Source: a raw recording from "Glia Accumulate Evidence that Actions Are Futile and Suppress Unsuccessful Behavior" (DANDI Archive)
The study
The authors image calcium in neurons, radial astrocytes (glia) or both across the brain of paralysed larval zebrafish in virtual reality, asking how the brain detects that actions are failing and switches between active and passive behaviour. Tail electrodes record fictive swim commands while a forward-drifting grating prompts swimming. In closed loop swims move the grating backward; in open loop this feedback is withheld.

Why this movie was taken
It is one of many recordings relating brain activity to swimming; this excerpt was placed around a randomly chosen stop in swimming and may be uneventful. Larva 20161022-1, 6 days old; GCaMP6f in radial astrocytes, brighter with more calcium. Light-sheet view from above, forebrain left, hindbrain right. Left panel: fluorescence; right: dF/F against each pixel's 20th percentile in the clip, 0 (black) to +33% (white). Mean of 4 mid-depth planes, pixels binned 5x5, so single cells may not resolve; no motion or bleaching correction. 150 frames, about 0.4 s apart, 0 to 60.29 s; scale not recorded. Open loop throughout; grating at 2x speed 6.7-7.1 and 47.2-47.6 s. Swimming: 4 bouts 5.9-9.1 s, 7 bouts 18.9-27.0 s (strongest 23.0 s); none detected otherwise.

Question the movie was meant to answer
Does radial astrocyte calcium change during the clip, where and when, and how does any change relate to swim bouts, pauses and grating speed?

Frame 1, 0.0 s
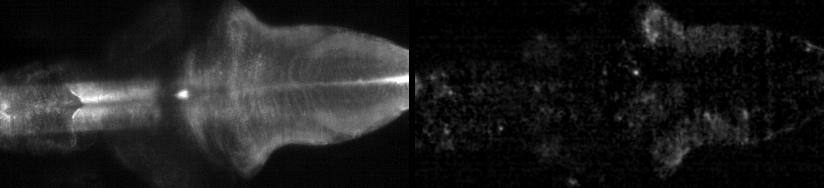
Radial astrocytes, the main astrocyte-like glia of the larval zebrafish brain, fill the hindbrain here. Typically their cell bodies line the midline ventricle and send long processes out to the lateral brain surface, past synapses and axons. GCaMP6f fits this layout, with a bright midline and fine, curved transverse striations across the hindbrain that are probably bundles of processes. In other work, these cells raise calcium through release from internal stores, often driven by noradrenaline, over seconds rather than the milliseconds of neuronal spikes, and can influence nearby circuits.

The experiment asks whether this network registers the futility of swimming. The forward-drifting grating urges the fish to swim, but in open loop its fictive swims win no visual feedback. Failed effort could therefore accumulate before a pause.

At present the fish is not swimming, and most of the network is near its calcium baseline. The central and caudal hindbrain is almost silent. Calcium is modestly raised in the rostrolateral hindbrain on both sides, and in a small patch farther caudally on one side. That could be a fading earlier event, local spontaneous activity, or bleaching, since no frame precedes this one. Scattered forebrain specks are close to noise.

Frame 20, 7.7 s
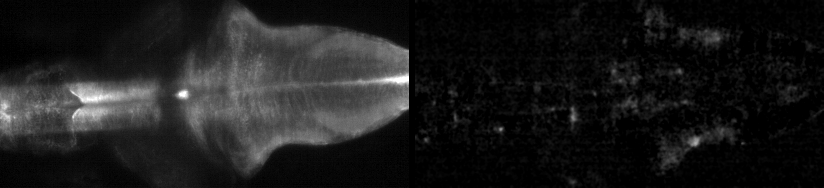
The radial astrocytes first settled toward baseline, then gave a first, faint sign of a response in the caudal hindbrain as the fish began swimming. The initial rostrolateral signal faded over about 2-4 s while the fish was still, which fits clearance of calcium left from an earlier event. Such a quick, regional fall makes bleaching, which I offered earlier, unlikely.

Swimming began at 5.9 s, yet at 6.5 s the network was still almost silent. At 6.9-7.3 s two faint bands, about 2-3% above baseline, flanked the caudal midline, and they were gone again by 7.7 s. Brief motor-related input from one bout could do this. However, the grating also sped up at 6.7-7.1 s, so effort and visual motion cannot be separated. The lateral hindbrain patches at 7.7 s are stronger, about 5%, but both margins already brightened and dimmed together by that much every second or two before any swim, as at 5.3 s. They are therefore not evidence of a swim response, and no lasting, network-wide rise is present so far.

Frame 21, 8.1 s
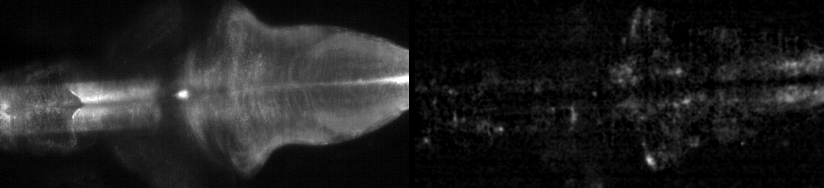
Radial astrocytes in the caudal hindbrain now respond clearly, about 2 s after swimming began and while the bouts continue. Within one 0.4 s step, calcium rose by about 9% on both sides of the midline in two near-symmetric bands, at the site of the faint bands of 6.9 s, with fainter signal reaching forward. The midline, where the cell bodies should lie, stays dark, so the rise probably sits in processes running through the medial neuropil. The symmetry suggests a shared input, perhaps noradrenaline or local motor-related activity; which one, the glial signal cannot say.

The lateral patches from 7.7 s mostly faded in the same step, leaving one bright rostrolateral spot and some rostral signal, as expected if they belong to the flicker the margins show at rest.

This pattern change is abrupt for glia. The brain does not shift measurably sideways or lengthwise during the step, so calcium is favoured, although a small movement in depth, or some signal from neurons mixed in with the glia, cannot be excluded. The faster grating ended about 1 s ago and also remains a possible trigger.

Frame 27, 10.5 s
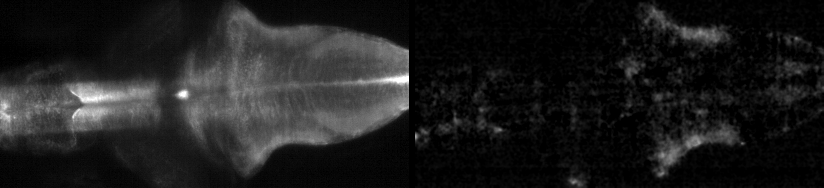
Radial astrocyte calcium has moved from the medial caudal hindbrain to its lateral margins as swimming ended. The paired caudal bands persisted at the same sites at about 8%, surged to 16% at 9.3 s, just after the last bout (9.1 s), and were nearly gone by 10.5 s. That persistence and decay favour real calcium. The timing fits brief, motor-related input to glial processes there, and the separate rises at 6.9, 8.1 and 9.3 s would suit one pulse per bout for most of the four bouts.

The lateral glia behave differently. Over 9.7-10.5 s, after swimming stopped, they brightened into continuous strips along both margins, where the processes probably end, reaching 7-10%, more than the flicker seen at rest. One rostrolateral corner was already up by 8.5 s, during the bouts, so part of the lateral response began before the stop. This slower, bilateral rise could be delayed store release or an integrated signal of failed effort, perhaps noradrenergic. The earlier grating pulse remains an alternative. Because most of the strip formed after the last bout, it cannot yet be credited with stopping it.

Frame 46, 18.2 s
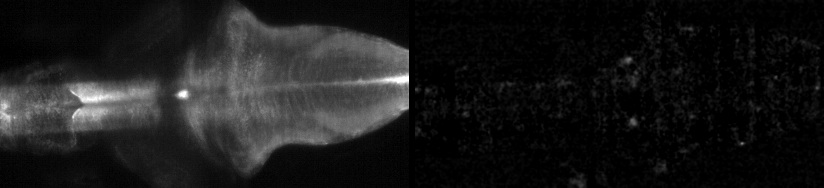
The radial astrocytes are clearing their post-swim calcium and returning to baseline while the fish stays still. The strips along both lateral hindbrain margins look halved at 10.9 s, but they brighten again at 12.5 s: averaged over the margins' second-scale flicker, they hold near 6% on one side until almost 14 s, decline slowly on the other, and are close to baseline by 15 s. A faint remnant flickers until about 17 s. This multi-second fall probably reflects waning input plus calcium being pumped out or back into stores, and its spatially restricted course again argues against bleaching.

The grating kept drifting without feedback, so steady visual drift alone does not hold this signal up; a transient trigger, such as the bouts or the speed pulse, fits better.

The pause outlasts the calcium by some 4 s. Elevated calcium at the margins therefore is not needed throughout to keep the fish still, although a slower downstream effect could persist. By 18.2 s, just before swimming resumes, only small spots remain in the rostral hindbrain on both sides, too weak to call a pre-swim signal.

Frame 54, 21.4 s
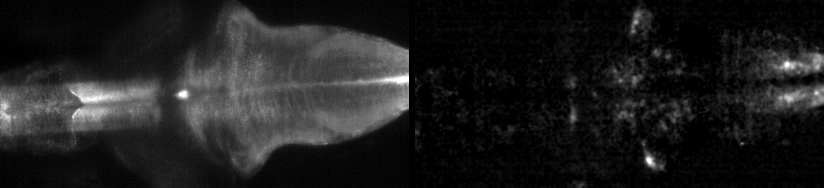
Radial astrocytes in the caudal hindbrain are responding to swimming again, and this time without a change in grating speed. Bouts resumed at 18.9 s, yet the caudal glia stayed near baseline until 20.2 s. At 20.6 s two faint bands, about 5%, appeared beside the midline, dimmed at 21.0 s, and returned much brighter at 21.4 s, about 13%, near-symmetric on the two sides. The sequence repeats the first episode: a silent start, a faint pulse 1-2 s in, then a strong one. The speed pulse I kept as a possible trigger is therefore not needed for this component. The first bout probably leaves too little calcium to see, and later bouts drive these processes through motor-related or neuromodulatory input.

Rostral hindbrain glia also brighten, first diffusely near the midline from about 19.4 s and then at paired lateral spots. A flash along both margins at 19.8 s is gone in the next frame and is no larger than their flicker at rest. The long marginal strips that followed the first episode have not returned.

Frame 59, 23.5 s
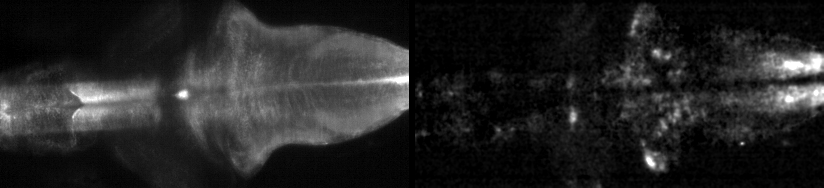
Radial astrocytes in the caudal hindbrain are building up calcium as the unrewarded bouts continue, in sharp pulses on a rising floor. The paired caudal bands dim to about 8% by 22.3 s, rebound to 18% at 22.7 s, dim to 12% at 23.1 s, then at 23.5 s become the brightest and widest so far, about 24%, just after the strongest bout (23.0 s). Each peak exceeds the last, and so does each dip between them, which fits calcium summing over bouts. The pulses recur roughly once a second, close to the spacing of the bouts, so each probably follows one of them. Such fast pulses are unusual for glia and could include some neuronal signal; the slow floor is the more typical glial part.

Whenever the bands dim, faint patches appear along both lateral hindbrain margins, and they fade again when the bands return. The margins flicker in step on both sides at rest as well, so this need not be a twitch. The brain shows no measurable sideways or lengthwise shift, though a small movement in depth could still contribute to the marginal part. The continuous strips have not yet returned.

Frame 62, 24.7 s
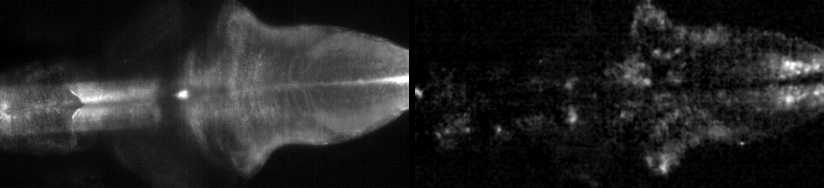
Caudal hindbrain radial astrocytes hold their highest calcium so far for about a second after the strongest bout, then fall partway. The paired bands peak near 29% at 23.9 s, stay bright at 24.3 s and drop to about 15% by 24.7 s. The brightest spots within them keep their positions, so the same processes remain active, and the dip stays above the previous one (12%). A pulse from the 23.0 s bout, and perhaps a following one, on a still-rising floor explains this better than a momentary twitch.

As the bands dim, both lateral margins brighten from the rostrolateral hindbrain backward, to about 8%, after being unusually dark at the 23.9 s peak. This is the alternation I described at 23.5 s, but the patches are now broader and about twice as strong as in the earlier dips, and one rostrolateral corner has climbed fairly steadily since 21 s. A real marginal rise is therefore probably starting while the fish still swims. Swimming continues until 27.0 s.

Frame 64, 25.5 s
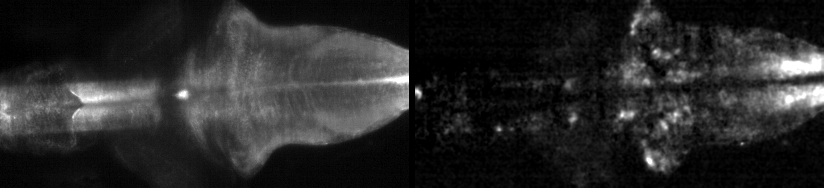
Caudal hindbrain radial astrocytes are regaining high calcium while the unrewarded bouts continue, so the fall at 24.7 s was a dip and not the end of their response. The paired bands recover slightly and spread faintly forward by 25.1 s, then in one step return to about 28% by 25.5 s, with parts at the top of the dF/F scale, more fully on one side. The same spots brighten in place, so the same processes are probably loading with calcium from repeated motor-related or neuromodulatory input, most simply another bout.

The marginal patches behind the rostrolateral corners last through 25.1 s and dim just as the bands jump. They do not fall back to where they were, though: both margins keep about 3% at this band peak, whereas they were at or below baseline at the last one (23.9 s). Their floor is climbing beneath the alternation, which supports the lateral glial rise I suggested at 24.7 s. Rostrolateral and rostromedial glia also stay active or brighten alongside the caudal bands, so rostral and caudal hindbrain glia are both engaged before swimming stops.

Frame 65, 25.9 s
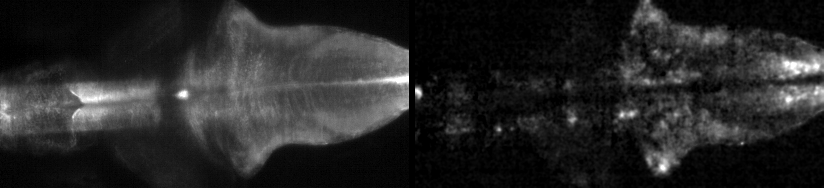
Caudal hindbrain radial astrocytes still hold raised calcium, but their peak lasted only about one frame and their signal has already fallen by about a third, to near 19%, while the fish is still swimming. The paired bands shrink from near-continuous saturation to separate bright spots at the same sites on both sides, so the same processes probably remain loaded. Losing this much within 0.4 s is fast for glial clearance, given that the marginal strips after the first episode took seconds to fade. A brief, bout-linked pulse, perhaps partly neuronal, riding on a slower glial floor would explain it.

As the bands dim, glia along both lateral margins brighten to about 11% just behind the rostrolateral corners, and thin rims appear along both caudal edges. The alternation repeats, but each return of the margins is now stronger than the last. Matching rims on both sides could still reflect a small movement in depth. The growth from one cycle to the next points to a real marginal rise, under way before the last bout at 27.0 s.

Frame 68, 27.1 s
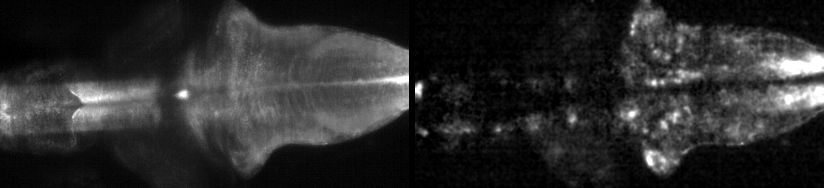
Caudal hindbrain radial astrocytes are again at their highest calcium as the swim episode ends, much as they surged around the last bout of the first episode. The paired bands dim to about 13% at 26.3 s, then recover over two steps, with the same spots brightening by 26.7 s and merging into broad areas at the top of the dF/F scale by 27.1 s, about 30%, more fully on one side. This stepwise refilling at fixed sites fits processes still driven by motor-related or neuromodulatory input. The rise starts before the last bout at 27.0 s, so that bout cannot be its only cause.

The marginal strips swing between about 15% at 26.3 s and 7% at 27.1 s, but averaged over these swings they have climbed from about 2% near 23 s to about 10%. The marginal rise has therefore largely happened during the futile bouts, before the stop. In other work noradrenaline-driven astroglial calcium is needed for futility-induced passivity [PMC12265949], so this order suits a contribution to stopping, without showing one. Rostral hindbrain glia also brighten in scattered spots, beside the midline and in one rostrolateral corner.

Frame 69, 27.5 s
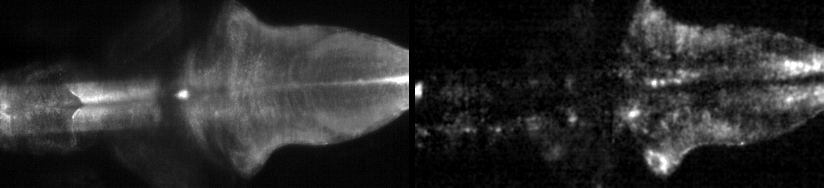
Caudal hindbrain radial astrocytes begin to lose their calcium signal once swimming has stopped (last bout 27.0 s), while glia along both lateral hindbrain margins keep gaining. The paired caudal bands fall within 0.4 s from about 30% to 20%, from broad areas at the top of the dF/F scale to a row of separate spots on one side and a weaker patch on the other. The spots keep their sites, so the same processes probably remain loaded as motor-related or neuromodulatory input wanes.

Marginal glia behind both rostrolateral corners brighten diffusely in the same step, to about 15%, as high as their best moment during the bouts. Part of this single step belongs to the alternation seen throughout swimming, but it lies on a climb that has continued for several bouts, so a movement artefact is a poor explanation for the level itself.

Rostral hindbrain glia do not shut off together. Many scattered spots fade, but one rostrolateral corner and a row beside the midline stay bright, suggesting locally different calcium clearance or input.

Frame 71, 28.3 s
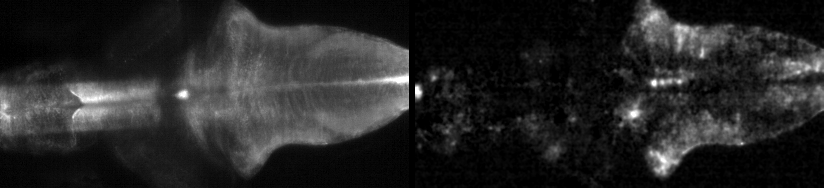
Radial astrocytes in the caudal hindbrain are clearing calcium now that the bouts have stopped, while glia along both lateral margins stay active. The paired caudal bands lose their saturated spots by 27.9 s but change little by 28.3 s, at about 12-14%. The fast step fits the end of the last bout-linked pulse; the slow phase fits glial clearance of the floor built up during swimming.

The marginal glia brighten further by 27.9 s and largely hold at 28.3 s, at about 14-18%, now with short transverse streaks that match the orientation of their processes. The signal remains weak caudally. With no bout and no rebound of the bands, the alternation has ended, and what is left is the level the margins reached during the bouts, now sustained. This favours real glial calcium, as after the first episode.

In the rostral hindbrain, the row beside the midline persists, and one bright spot shows fine radiating extensions, perhaps calcium in the processes of one or a few astrocytes. Such sustained local activity argues against a uniform shutdown with the stop.

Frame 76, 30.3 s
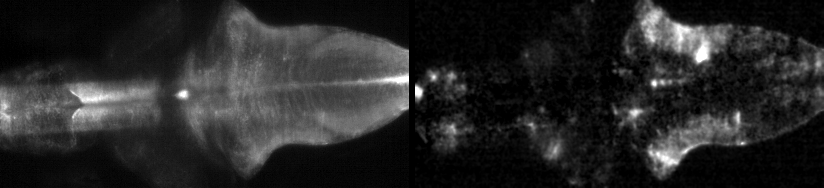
Radial astrocytes along both lateral hindbrain margins are sustaining raised calcium more than 3 s after the last bout. From 28.7 s the strips hold near 19-24% on one side and 11-12% on the other without alternating with the caudal bands, which fade away slowly. Most of this level was reached during the bouts; since the stop one side has edged upward and the other has been flat. Slow integration of repeated input, perhaps noradrenergic with store release, fits this pace. Because the strips rose before the stop and stay up through it, they could both help end swimming and maintain the pause, but timing alone does not show either.

Within one strip, a thin streak at the medial edge grows steadily over 2 s into a large spot at the top of the dF/F scale. Calcium is probably spreading through one astrocyte or a few neighbours; a much smaller streak appears across the midline, farther caudally. Meanwhile the row beside the midline dims from its caudal end, and patches farther forward brighten, chiefly in the lateral midbrain, so glial regions follow separate time courses.

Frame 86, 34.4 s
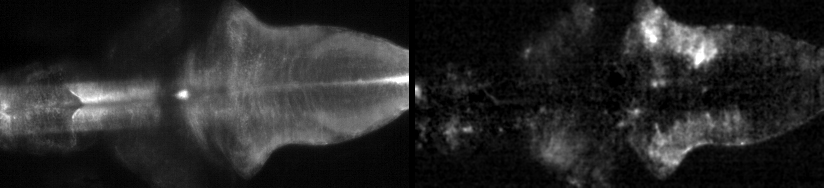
Radial astrocytes along both lateral hindbrain margins hold raised calcium more than 7 s after the last bout, while activity near the midline winds down. After the first episode the strips were lower, about 6%, and close to baseline 6 s after the last bout. A stronger, longer response after seven bouts than after four fits glia integrating unrewarded effort, perhaps through noradrenaline, though two episodes cannot establish that. The fish remains still, so a role in maintaining the pause stays possible.

Within one strip, the large saturated spot stops growing at about 31-32 s. Its calcium appears to extend laterally and caudally by 33.2 s, then its core shrinks, while a second, rostrolateral patch brightens and persists. Neighbouring astrocytes or processes are probably recruited as others clear. The midline row shrinks to two fading spots, and forebrain and caudal signals weaken.

Diffuse signal also rises on both sides of the midbrain, in the region of the optic tectum, to about 40% and 28% of its very dim baseline. It lags the margins by some 3-4 s and the tissue-free surround barely brightens, so scattered light is an unlikely source; slower recruitment of tectal glia is more probable.

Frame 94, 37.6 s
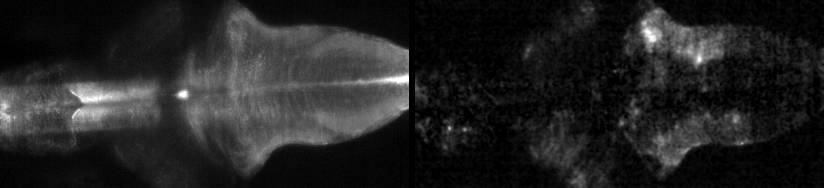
Radial astrocytes along both lateral hindbrain margins are now slowly clearing the calcium they gained around the swims, about 10 s after the last bout. The strips dim gradually on both sides, to roughly half of their highest level, without the alternation with the caudal bands seen during swimming, which fits waning input and calcium being pumped out or back into stores. After the first, shorter episode the whole decline had finished within about 6 s of the last bout.

Clearance differs locally. The large medial-edge spot shrinks in place to a small core, with no sign of its calcium spreading further, while the rostrolateral patch on the same side stays close to the top of the dF/F scale, perhaps through continued local store release or input. The last two spots beside the midline fade into the background by about 36 s, and forebrain activity dwindles to a few points.

Lateral midbrain signal weakens too, after peaking later than the margins, as slow clearance from a late-recruited glial region would. The fish stays still even as the marginal calcium falls, so this decline does not by itself release swimming.

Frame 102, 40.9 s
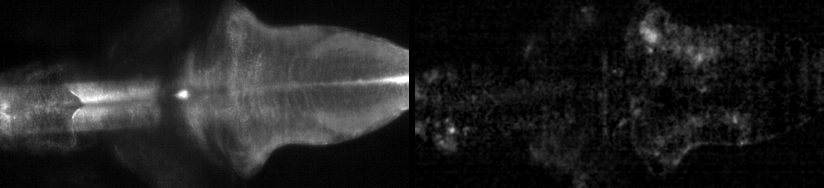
Radial astrocytes along both lateral hindbrain margins keep clearing calcium, now about 14 s after the last bout. The strips fade unevenly, with a brief dip near 39.2 s and partial recovery by 39.7 s, so the extra dimming at 40.9 s may be partly flicker on a slower decline. This slow fall fits waning input, with calcium being pumped out or returned to stores.

Small sites outlast their surroundings. The rostrolateral patch dims but stays the brightest, while the core of the medial-edge spot blurs into the weak signal around it. Across the midline, a small spot persists within the fading strip. Local release or slower clearance probably differs between neighbouring glia.

The diffuse lateral midbrain signal fades over the same seconds, after its later rise, which fits a glial response shared between midbrain and hindbrain but recruited at different times. A forebrain cluster brightens slightly at 40.9 s, too briefly to interpret. The caudal bands remain quiet, and this pause already exceeds the roughly 10 s one after the first episode. Longer marginal calcium thus accompanies a longer pause, but two episodes cannot show cause.

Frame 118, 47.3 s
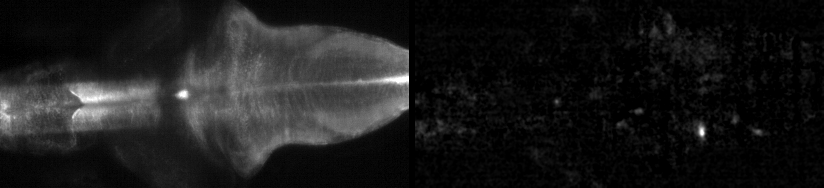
Radial astrocytes along both lateral hindbrain margins finish clearing their post-swim calcium, leaving only faint residue about 20 s after the last bout. The strips fade gradually, the rostrolateral patch losing most of its signal between 42.1 and 45.3 s. This steady fall fits waning input and calcium removal. The diffuse lateral midbrain signal is also almost back to baseline.

The fish remains still with the margins almost at baseline, as late in the first pause. Continued high marginal calcium is therefore not needed to keep it still, though slower downstream effects may outlast it.

Against this decline, a small spot in the opposite lateral hindbrain emerges at about 43 s, brightens until about 46.5-47 s and stays bright at 47.3 s, with weaker spots farther caudally and beside the midline. One astrocyte or a few processes are probably releasing stored calcium locally. No bout preceded it closely, and it rose before the grating sped up at 47.2 s, so neither readily explains it. Any response to that pulse has yet to show.

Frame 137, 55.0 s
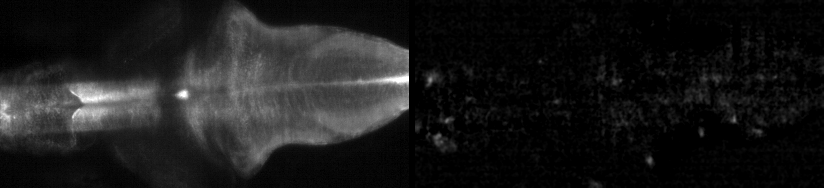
Radial astrocytes stay near baseline through the grating pulse at 47.2-47.6 s: neither the caudal bands nor the marginal strips appear over the next 7 s or so, and the fish does not swim. After the first episode the strips formed within about 3 s of the pulse, so this failure weakens the visual-trigger alternative I kept at 10.5 s and favours swimming, though responsiveness may have changed since.

The bright lateral hindbrain spot had reached its height at about 46.5-47 s, before the pulse. It stays bright until about 49 s and then fades in place to a faint remnant by 55.0 s, while two weaker neighbours persist. The pulse therefore did not evoke it. This course probably reflects slow clearance in one astrocyte or a few processes, without spread to nearby glia.

Forebrain clusters on both sides brighten by 52.6 s and partly persist, perhaps local spontaneous activity. At 55.0 s faint signal covers the medial caudal hindbrain as the margins darken. With no detected bout, the flicker seen at rest is as likely as a glial rise.

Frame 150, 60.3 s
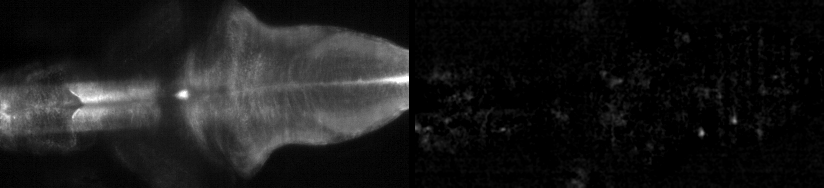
Radial astrocytes end the clip near baseline, with the fish still about 33 s after its last bout and 13 s after the grating pulse. Neither the caudal bands nor the marginal strips return, which further supports swimming over visual motion as their trigger. The faint medial caudal haze of 55.0 s thins within about a second, and other weak patches come and go, so it was probably flicker.

Only local activity remains. The lateral hindbrain spot that was brightest near 47 s does not disappear: after its low at about 55-56 s it brightens again weakly by 57.5-58 s and is still lit at the end. Its neighbour slightly farther caudally stays lit too, while the most caudal one fades. Single astrocytes or a few processes probably release stored calcium independently.

Across the clip, the caudal bands rose during both swim episodes. The marginal glia began to rise during the second episode, several bouts before the stop, and stayed up long after both stops. That course fits integration of unrewarded effort, but without closed-loop swims, futility cannot be separated from swimming itself, nor can glia be shown to cause the pauses.

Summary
Radial astrocytes respond over seconds, probably integrating motor-related and neuromodulatory input, such as noradrenaline, through store calcium release. Here two hindbrain regions responded differently. Paired medial caudal bands gave sharp pulses during swimming. In the first episode (5.9-9.1 s) they appeared faintly at 6.9 s, clearly at 8.1 s and peaked at 9.3 s (16%). In the second (18.9-27.0 s) they pulsed at 20.6, 21.4, 22.7, 23.9, 25.5 and 27.1 s, up to 30%, on a rising floor that then cleared slowly. Lateral marginal glia changed more slowly. After the first swims strips formed by 10.5 s, averaged about 6%, and were near baseline by 15 s. In the second episode they began to climb around 24 s, had most of their rise by the last bout, held until about 34 s, halved by about 38 s and had nearly cleared by 47.3 s. Lateral midbrain glia followed 3-4 s later. Stillness outlasted all of them. The later grating pulse evoked neither pattern; only small local events remained at 60.3 s.

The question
Partly answered. Glial calcium does change. Medial caudal signal pulses within 1-2 s of the start of each swim episode and falls when swimming ends; the pulses are probably linked to single bouts, since they nearly match the bout number here and match it in two other larvae of the dataset. Marginal glia rise more slowly, mostly after the first stop but largely before the second, and more strongly and lastingly with seven bouts than with four. Grating speed is an unlikely trigger: the second episode had no pulse, and the 47.2 s pulse evoked neither pattern. The marginal rise before the second stop suits a role in stopping, as astroglial calcium has in other work [PMC12265949], but does not show it, and stillness outlasts the calcium. The margins also flicker by a few percent at rest, and some fast dips during bouts may be movement in depth; no shift in the image plane was found. Without closed loop, futility cannot be separated from swimming.

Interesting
1. The medial caudal bands follow swimming in fast pulses on a slow floor, while the margins integrate. The pulses halve in under a second, fast for glia, so some neuronal signal or contamination is possible; in a two-colour larva of the dataset the glial signal was slow and smooth. The two time courses are fairly sure; their mechanism is not. Test: sparse, strictly glial labelling with a calcium-insensitive reference, alongside a noradrenaline sensor, then block alpha1-adrenergic receptors.

2. The marginal signal is small and back near baseline about 6 s after the first episode, but larger, and only half cleared some 11 s after the second. Glia may store a graded record of recent effort, or clear calcium more slowly after heavy loading. Confidence is low, with two episodes. Test: vary bout number and feedback independently, and perturb store reuptake.

3. Individual sites act alone: a medial-edge spot enlarges within one strip after 28 s, and a lateral hindbrain spot glows at rest from 43 s, peaks near 47 s before the grating pulse, fades, and weakly rekindles before the end. These may be local store release within one or a few astrocytes. Local calcium is likely; single-cell origin is a guess. Test: sparse labelling at full resolution, with neuronal activity silenced or store release blocked.

